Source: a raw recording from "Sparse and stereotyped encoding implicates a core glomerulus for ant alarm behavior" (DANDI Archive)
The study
The authors image odour-evoked calcium signals in the antennal lobe, the brain's first smell centre, of living clonal raider ants (Ooceraea biroi), and ask how alarm pheromones are represented across glomeruli and how alike this is between individuals. General odorants and a paraffin oil control were also tested.

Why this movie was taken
It is one of many recordings, from the general odorant experiment, and was not chosen for what it shows. A 60-day-old transgenic worker expresses GCaMP6s in olfactory sensory neurons, whose axons end in the glomeruli; brighter means more calcium. Propionic acid (48%) is given from 2.3 to 7.3 s. Two-photon imaging of the right antennal lobe; up is lateral, right is anterior, though the picture may be rotated or mirrored. Left: fluorescence, dim planes brightened. Right: rise over the first two volumes, black 0% or less, white +150%; falls are not shown. Both are maximum projections of 8 of 33 planes (35-140 µm deep, 15 µm apart), so depths overlap and activity between planes is missed. 40 volumes, about 1.2 s apart, 0-47.18 s; 0.385 µm per pixel. Sideways shifts were corrected; movement or depth drift can still cause speckle, patches or bright edges on the right.

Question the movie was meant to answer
Does fluorescence in the antennal lobe change around the propionic acid stimulus, and if so where, when and for how long?

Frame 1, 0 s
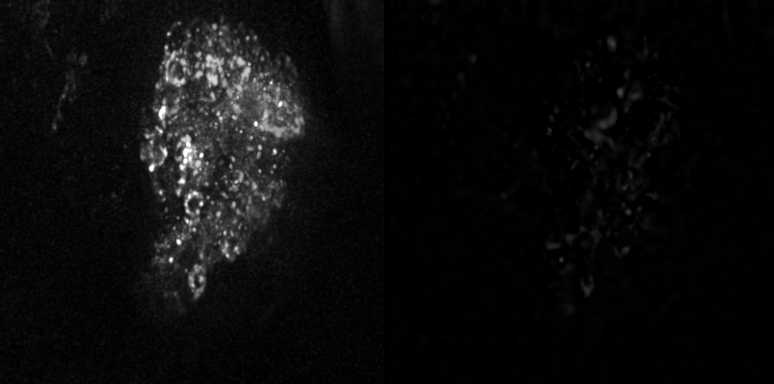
The right antennal lobe is at rest, about two seconds before propionic acid arrives. Olfactory sensory neurons in the antenna send axons here. In insects generally, neurons sharing a receptor converge on the same glomerulus, where they synapse onto projection neurons and local interneurons, so an odour becomes a pattern of active glomeruli. Ants have unusually many, about 500 in this species. An odorant that opens receptor channels makes the neurons fire, and calcium enters their terminals. GCaMP6s reports that input, rising within a second or so and decaying more slowly.

Resting GCaMP6s already outlines the lobe. Several glomeruli appear as rings, probably because sensory terminals concentrate in their outer shell, while the many bright puncta may be axon swellings or indicator aggregates. Elsewhere overlapping depths blur glomerular borders.

The rise map is nearly dark, as expected for a volume that helps define its own baseline. Its faint crescents and specks mean only that this volume was slightly brighter there than the two-volume average; small tissue movement or spontaneous activity could explain them. The test is whether propionic acid fills whole glomeruli with calcium signal. In flies, many acids act through ionotropic receptors, so neurons lacking the indicator could respond unseen.

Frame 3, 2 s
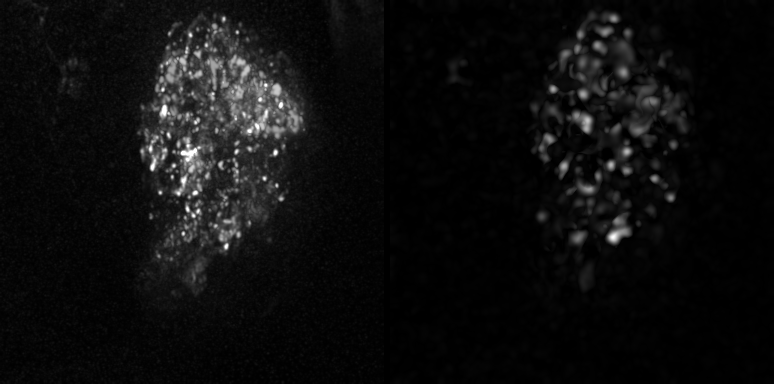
The brain has most likely shifted in depth just as propionic acid is due, so this is not yet convincing evidence of an odour response. Calcium entry can brighten sensory terminals but cannot rearrange them. Yet the ring-shaped glomerulus at the tapered end of the lobe, sharp at 0 s and a little softer at 1 s, is now a diffuse patch, and the puncta form a new pattern. The beaded process outside the lobe has changed too, as expected if the sampled planes now cut different tissue.

That would explain why the rise map suddenly fills with blobs and crescents across nearly the whole lobe, rather than a few complete glomeruli. The third volume starts at about 2.4 s, close to nominal onset, but the puncta had already partly rearranged between the first two volumes. The movement therefore probably began before the odour, for example through head or gut muscle contraction, rather than as a reaction to it. A real glomerular response could be hidden within this mosaic; it should persist, or reappear, once the anatomy returns.

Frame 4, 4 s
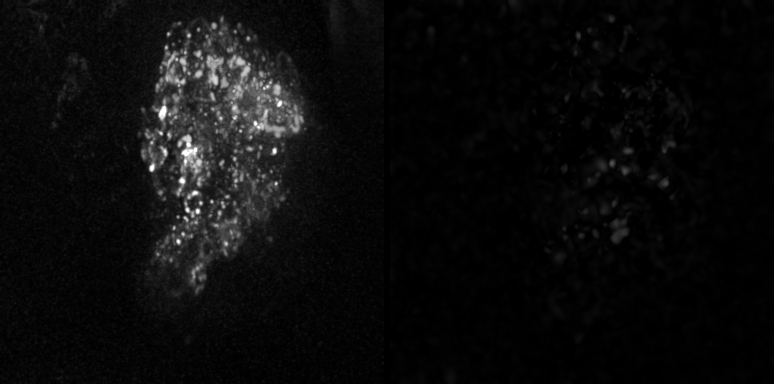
The brain has sprung back to nearly its resting position, and most of the apparent lobe-wide activation has gone with it. The ring-shaped glomerulus at the tapered end is back, as are rings along the lobe's edge, and the beaded process outside the lobe has re-formed. This strongly supports a brief depth shift: propionic acid should still be flowing, and GCaMP6s usually decays too slowly for so many sensory terminals to dim this far within about one volume.

With the anatomy restored, no large set of glomeruli is strongly active. The best candidate for a real response is a faint two-lobed patch just above the tapered end, where the rise was strongest during the shift; a few small spots in mid-lobe also remain. Sensory terminals there may be taking up calcium, but a small leftover depth offset could produce the same faint signal. A true response should persist or grow while the ring-shaped glomeruli stay in place.

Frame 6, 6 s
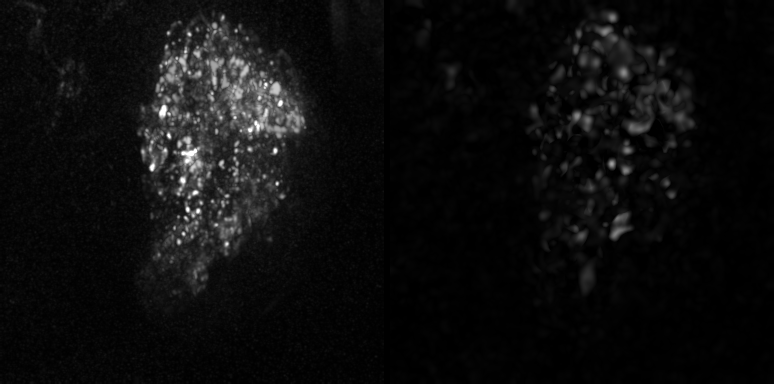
The brain has probably moved in depth again, in both directions, so still no glomerulus shows a convincing response to propionic acid, although the odour should still be flowing. About a second ago the ring-shaped glomerulus at the tapered end was sharp, and a different scatter of small patches was raised. Now that ring has blurred into a diffuse patch, as in the first shift, while crescents and blobs spread across the lobe, densest in its broad upper part. The beaded process outside the lobe changes as well, which fits moving tissue better than odour-driven calcium in sensory terminals.

The two-lobed patch I proposed as a response now looks more like a depth effect: it faded while the ring was sharp and returned when the ring was lost, rather than persisting. The repeated displacement suggests muscle activity, perhaps of the gut or head, or haemolymph pumping, rather than one startle at odour onset. A weak response could still be hidden.

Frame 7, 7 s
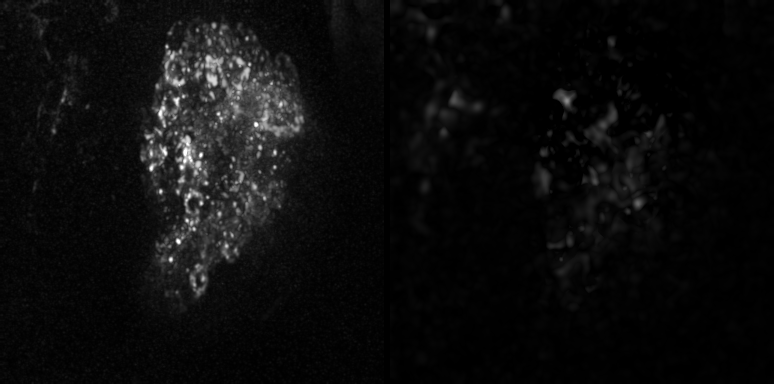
The brain has moved back close to its resting depth as propionic acid delivery ends, and a first possible odour signal appears. An oval patch on the lobe margin facing the beaded process, dark at 5 s and barely raised at 6 s, is now brighter although the ring-shaped glomeruli at the tapered end, in mid-lobe and along the edge are sharp again. Sensory terminals there may be taking up calcium late in the stimulus. It is still faint, and should persist through the next movements if it is real.

Most crescents and blobs in the broad upper lobe have gone, and the two-lobed patch has vanished, which further supports a depth effect. A patch at the lobe's upper edge, another in mid-lobe and a faint haze toward the tapered half remain. Tissue beside the beaded process, outside the lobe, brightens as well, so local movement or stray light could still contribute.

The lobe as a whole is slightly dimmer, by about 7% against the start, which the rise map cannot show. Reduced calcium in resting terminals is possible, but so is an optical change.

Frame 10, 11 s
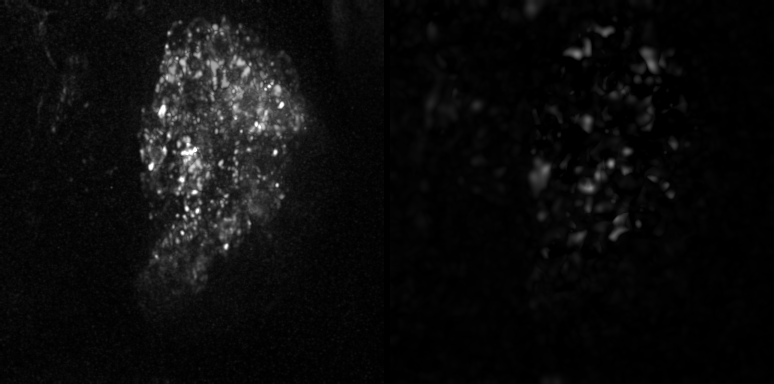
One site in the lobe now fits odour-evoked calcium entry better than anything earlier. The oval patch on the margin facing the beaded process, about 10 by 7 µm and so roughly glomerulus-sized, first appeared near 7 s and was brightest at about 10 s. At that moment the ring-shaped glomeruli were sharp and most of the rise map was dark, so a general depth shift does not explain it. Sensory terminals there probably took up calcium late in the stimulus and are clearing it slowly. In this same ant, ethanol brightens a patch at the same place during its own delivery, which fits a glomerulus responding to both odours, though a movement triggered by either odour is not excluded.

The smaller spot near the opposite margin is a weaker case: it was raised at 5 s, absent at 6 s and raised again at 7 s, following the brain's position. The haze I suggested as weak calcium entry had gone by 10 s while tissue outside the lobe was still raised, so neither is explained.

Now the brain has probably shifted in depth again, well after odour offset: the tapered-end ring is lost and crescents spread through the lobe. The oval patch survives, but the smaller spot does not.

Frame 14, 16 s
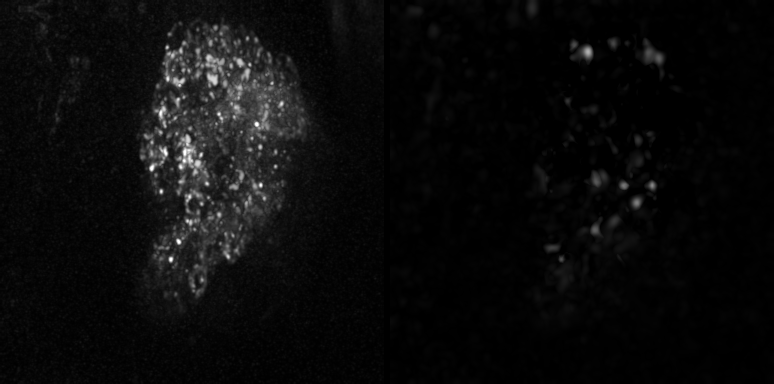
The oval patch on the lobe margin facing the beaded process is now the best candidate for an odour response, because it has faded on its own schedule. It was clear at 11 and 12 s, dimmer at 13 and 15 s, and is only a faint trace now. Over the same interval the surrounding crescents and blobs grew to a peak at 15 s, then mostly vanished. A slow decline through that upheaval fits sensory terminals clearing calcium after propionic acid ended. A drift at the lobe's edge could still mimic it, and tissue outside the lobe faded over much the same period.

The other signals probably reflect depth. The brain stayed displaced for about four volumes, longer than before, with several of the same shapes recurring, then returned within about one volume, restoring the rings at the tapered end and in mid-lobe. A sustained muscle contraction could do this. Spots left at the upper edge and in the lower mid-lobe probably mark a small residual offset.

With the rings restored, the lobe's resting fluorescence is about 15% lower than at the start. The drop began late in the stimulus and spans most of the lobe. Odour-evoked inhibition of sensory terminals, bleaching or an optical change could cause it, and the movie cannot separate these.

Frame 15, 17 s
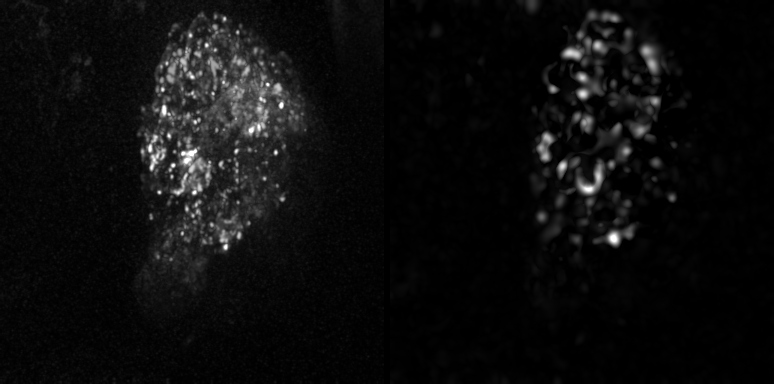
The brain has most likely shifted in depth again, about ten seconds after propionic acid ended and only about one volume after settling, so this renewed spread of signal is poor evidence for sensory input. The ring-shaped glomerulus at the tapered end has dissolved into haze and the beaded process outside the lobe has largely vanished, while blobs and crescents fill the upper and middle lobe. The brightest crescent, a U in mid-lobe, coincides with newly visible curved rows of puncta, so it is probably part of a glomerular shell brought into a sampled plane rather than terminals newly loaded with calcium.

The oval patch on the margin facing the beaded process stays a faint trace; the brighter cluster nearby lies farther up that margin. Because this shift did not revive the patch, the idea of slow calcium clearance there gains modest support, though shifts need not be identical. The recurring displacement, long after the odour, probably reflects the ant's own muscle activity.

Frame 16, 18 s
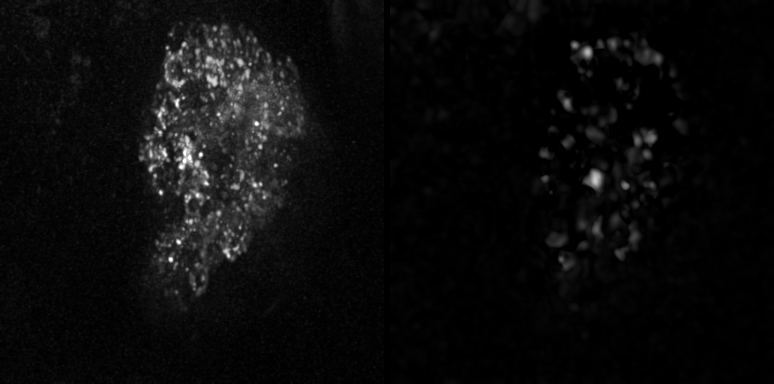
The brain has swung back through its resting depth and probably overshot to the other side, so the lobe-wide signal of a second ago was mainly displaced tissue rather than calcium in sensory terminals. Sharp puncta and a small ring replace the haze at the tapered end, while the rise map thins to scattered, mostly dimmer blobs. GCaMP6s would not normally clear from so many glomeruli within about one volume.

The mid-lobe U has gone, and a compact bright patch now lies about where its hollow was. One glomerulus cut through its terminal-rich shell on one side of rest and at another level on the other side could produce this switch. Fresh spontaneous activity there is possible, but odour-driven input is unlikely 11 s after propionic acid ended.

The pattern of puncta resembles the one at 16 s, but lies farther from that of the displaced volumes than the resting pattern does. The remaining blobs, along with faint brightening of tissue outside the lobe, fit such an overshoot. The oval margin patch can no longer be picked out with confidence, so it neither strengthens nor weakens as a candidate response.

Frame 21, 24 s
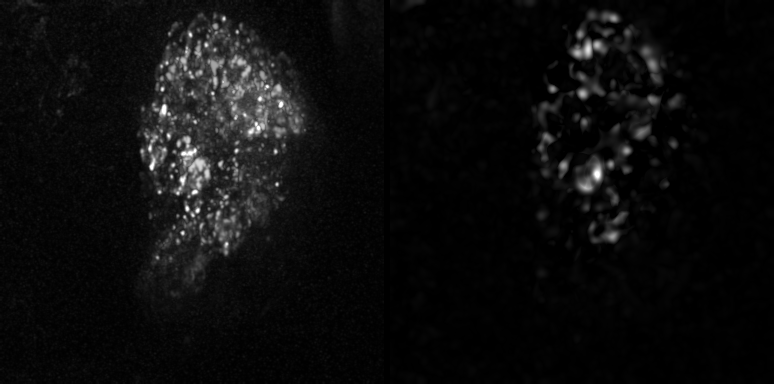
The brain settled gradually from the far side of its resting depth for about five volumes, then swung back to the first side within the last one, so the renewed lobe-wide signal is still poor evidence of sensory input. Most residual blobs faded by 23 s while the tapered-end ring stayed recognisable; now that ring is haze and crescents fill the lobe again.

The mid-lobe patch peaked at 19 s and declined by 23 s. Alone, that could pass for a spontaneous calcium transient, but a hollow oval, much like the U at 17 s, has now reappeared there, matching a bright oval cluster of puncta. Its return with displacement strengthens the idea of one glomerulus's shell entering a sampled plane.

A compact spot at the upper edge behaved differently: it was brighter at 22 and 23 s as its neighbours dimmed. It is not new, since the same spot was weakly present at 10 s and clear at 12 and 16 s. Such a stepwise build-up across changing positions fits a slow creep of the tissue, although spontaneous activity in those terminals is possible.

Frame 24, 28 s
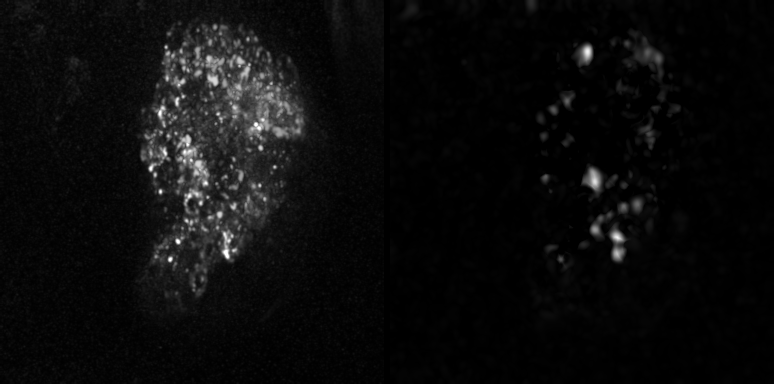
The brain stayed displaced for about three more seconds, easing slightly at 25 s and peaking at 27 s, then sprang most of the way back within one volume. Sensory terminals still show no convincing response, now some 20 s after propionic acid ended. The tapered-end ring and a small mid-lobe ring are sharp again, while most crescents have vanished faster than GCaMP6s would normally decay across so many glomeruli.

The mid-lobe site repeats its earlier switch: the U strengthens with displacement, then a compact patch takes its place on return, as at 17 and 18 s. This recurrence best fits one glomerulus sampled at two levels, rather than fresh calcium entry each time.

The compact upper-edge spot that I considered possible spontaneous activity now looks more like a depth effect, since a similar spot emerges here from a displaced cluster. Spots remaining in the lower lobe probably reflect incomplete return, although weak spontaneous activity cannot be excluded.

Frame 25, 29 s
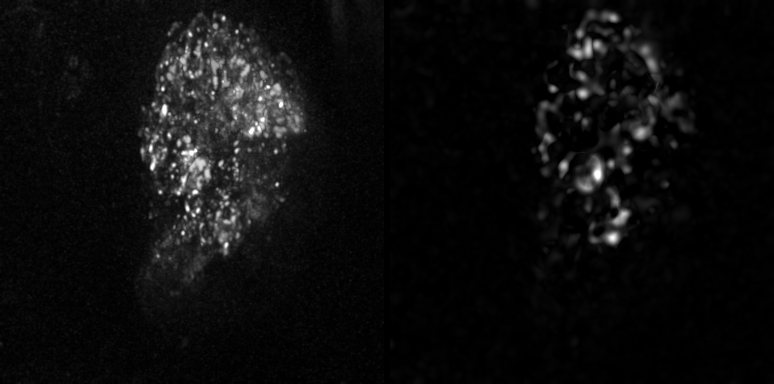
The brain has most likely shifted in depth again, only about one volume after nearly recovering, so this burst of signal is still poor evidence of calcium entry, some 22 s after propionic acid ended. The tapered-end ring and the small mid-lobe ring have both dissolved, while the lobe's upper margin reaches slightly farther out, with a new arc of signal there, as if a different level of tissue had entered the planes.

The mid-lobe glomerulus switches once more from a compact patch to a hollow oval, and the upper-edge spot gives way to a cluster. Both reversals match earlier displacements, so the brain seems to move repeatedly along a similar path.

Displacements to this side have now begun roughly every 4 to 7 s, during and long after the odour. That favours recurrent body movement, perhaps gut contraction or haemolymph pumping, over an odour reaction. The change between the two pre-odour volumes suggests that it was already under way before the stimulus.

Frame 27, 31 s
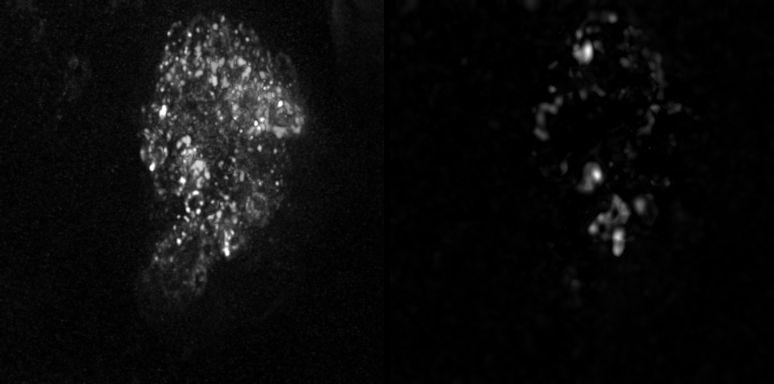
The brain held its displaced position for about two volumes, then sprang most of the way back within one, so sensory terminals still give no convincing sign of calcium entry, some 24 s after propionic acid ended. The mid-lobe U even strengthened slightly at 30 s while the rest of the pattern barely changed, then gave way to a compact patch. Now the rings in mid-lobe, at the tapered end and along the lower margin are sharp again, and most crescents have gone faster than GCaMP6s would normally decay.

What remains closely resembles earlier returns: a compact upper-edge spot, the mid-lobe patch and a lower-lobe cluster. Such leftovers have become stronger than in the first returns, at 4 and 10 s, so besides its back-and-forth movement the brain has probably crept slowly away from its starting position. A creeping rest position would leave the same patches after every return, even with the muscle fully relaxed. Sustained spontaneous calcium in the upper-edge terminals, masked during displacement, remains possible; if so, the spot should outlast full recovery of the surrounding anatomy.

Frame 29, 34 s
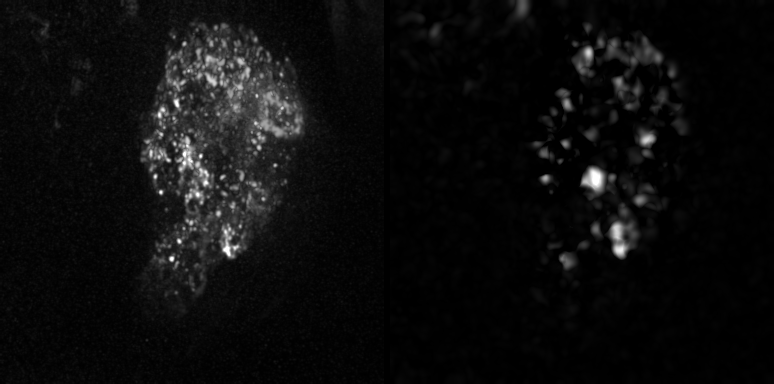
The brain did not settle: it came through near its resting depth and then moved on to the far side of it, opposite to the displacement at 29 and 30 s. At 33 s the mid-lobe ring was still recognisable but the tapered-end ring was blurred, and the whole pattern matched no settled position well, as if the brain was moving during that scan. Now the puncta are rearranged and the small mid-lobe ring is faint, yet a small ring is clear at the tapered end and the beaded process outside the lobe is visible. The mid-lobe glomerulus gives a compact, brighter patch rather than its hollow oval, much as at 18 and 19 s, when the brain had overshot in the same way.

In the lower lobe, the spot at the margin gave way to a curved band at 33 s, then reappeared. Such quick switching, with tissue outside the lobe brightening too, fits movement better than calcium entry into sensory terminals, some 27 s after propionic acid ended. The upper-edge spot has persisted, but with the anatomy still unsettled, spontaneous activity there remains untested.

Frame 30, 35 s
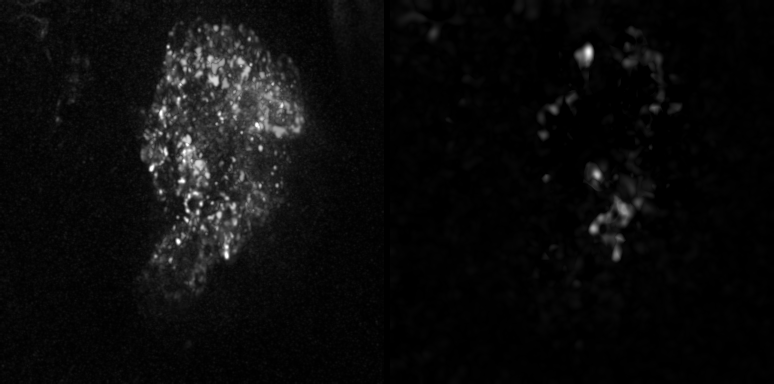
The brain has moved back toward its resting depth after a displacement lasting about one volume, so most of the signal at 34 s was again shifted tissue, not calcium in sensory terminals. The small mid-lobe ring is sharp again and the beaded process outside the lobe is visible, while scattered patches in the upper and middle lobe have dimmed or gone. The mid-lobe glomerulus keeps only a small bright core, as expected if its cut level is returning to the starting one.

The return is incomplete, because the lower-lobe spots have given way to a curved band like the one at 33 s. Such a repeat suggests the brain has come back to much the same offset position.

The upper-edge spot stays bright while its neighbours fade. That modestly favours spontaneous calcium in those terminals, but the remaining offset could equally hold it there, and about 28 s after propionic acid ended an odour response is unlikely.

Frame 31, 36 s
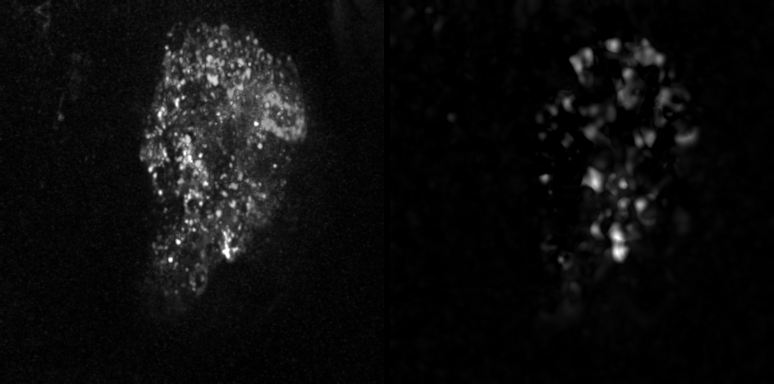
The brain has most likely swung again to the far side of its resting depth, as at 34 s, so the renewed signal is poor evidence of calcium entry, about 29 s after propionic acid ended. As then, the small mid-lobe ring is faint while a small ring remains at the tapered end, and the mid-lobe glomerulus gives a larger compact patch instead of a hollow oval. In the lower lobe, the curved band breaks up and the margin spot returns, coinciding with a bright cluster of puncta.

The upper-edge spot has dimmed and become a bent, two-lobed patch, which weakens my suggestion of spontaneous calcium there: a change of shape as the anatomy shifts fits a different cut through the same terminals better.

The brain has now alternated between two positions, near rest and beyond it, over successive volumes, faster than the earlier, longer displacements. Rhythmic muscle or haemolymph pumping could cause this, but sampling every 1.2 s cannot establish its true rate.

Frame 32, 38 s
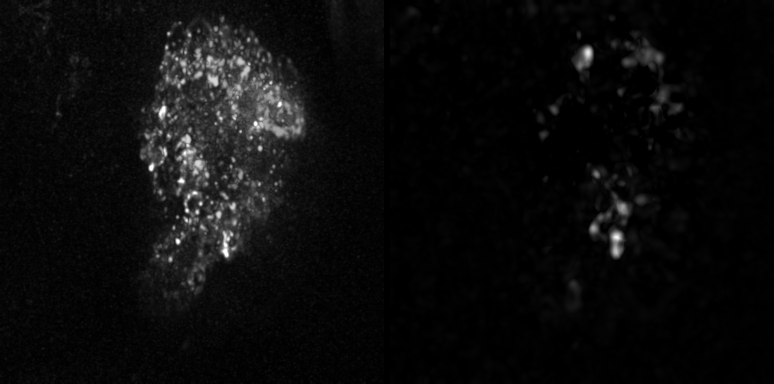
The brain has moved back toward its resting depth within about one volume, so most of the signal at 36 s was again displaced tissue rather than calcium in sensory terminals. The small mid-lobe ring and a ring on the lobe margin facing the beaded process are sharp, most patches in the upper and middle lobe have gone, and the mid-lobe glomerulus is again reduced to a small core.

The upper-edge site has changed from a bent, two-lobed patch back to a bright compact spot. Its shape now reverses with the anatomy, which further favours a changing cut through the same terminals over spontaneous calcium.

The lower lobe shows that the return is not an exact repeat: the curved band and the margin spot, which mostly alternated before, now appear together, the spot still matching bright puncta. My idea of two alternating positions was therefore too simple; the brain probably stops at a range of depths. Some 30 s after propionic acid ended, nothing here suggests odour input.

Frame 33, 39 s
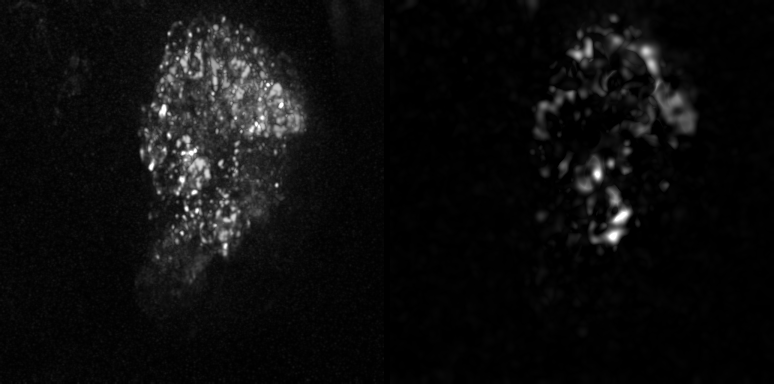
The brain has most likely made another full displacement to the first side of rest, its first in that direction since about 30 s, so this spread of signal is poor evidence of calcium entry, some 32 s after propionic acid ended. The tapered-end ring has dissolved into haze, the small mid-lobe ring is gone and the beaded process outside the lobe has faded. These are the changes seen at 24 to 30 s, not in the opposite shifts at 34 and 36 s.

The mid-lobe glomerulus again expands from a small core into a partly hollow oval, now with one bright side, over an oval cluster of puncta. The upper-edge spot breaks into a cluster, which again favours a changing cut through its terminals.

On the margin away from the beaded process, a broad patch lights up where a bright curved border has been replaced by packed, rounded profiles. Those are probably other glomeruli or terminal clusters entering the planes; calcium entry there cannot be excluded, but should outlast the return if real.

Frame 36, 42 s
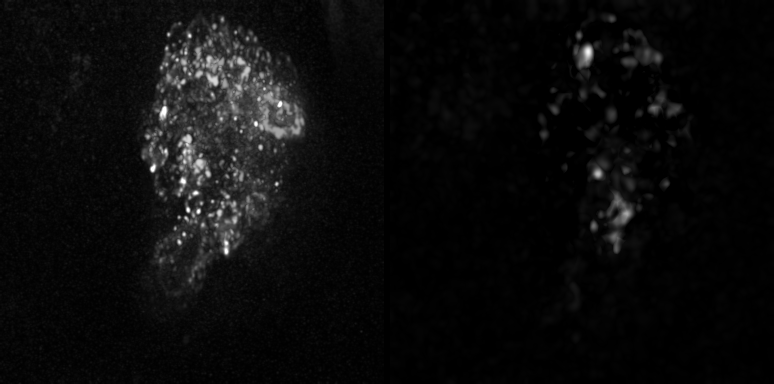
The brain held its displaced position for about three volumes, then sprang most of the way back within one, so sensory terminals still show no convincing calcium entry, some 35 s after propionic acid ended. The broad patch on the margin away from the beaded process now fails the test set for it: it stayed bright through 41 s, then nearly vanished just as the packed profiles gave way to the bright curved border again. GCaMP6s would not normally clear that abruptly, so displaced glomeruli or terminal clusters explain it better.

The mid-lobe U filled out at 40 s and is now a compact core, the upper-edge cluster is a single bright spot, and the lower-lobe spots have become a dimmer curved band. All three resemble earlier partial returns, and the tapered-end ring has re-formed, so the brain is probably pausing again just off its starting depth. Whatever moves it, perhaps sustained muscle contraction, seems to release faster than calcium signals decay.

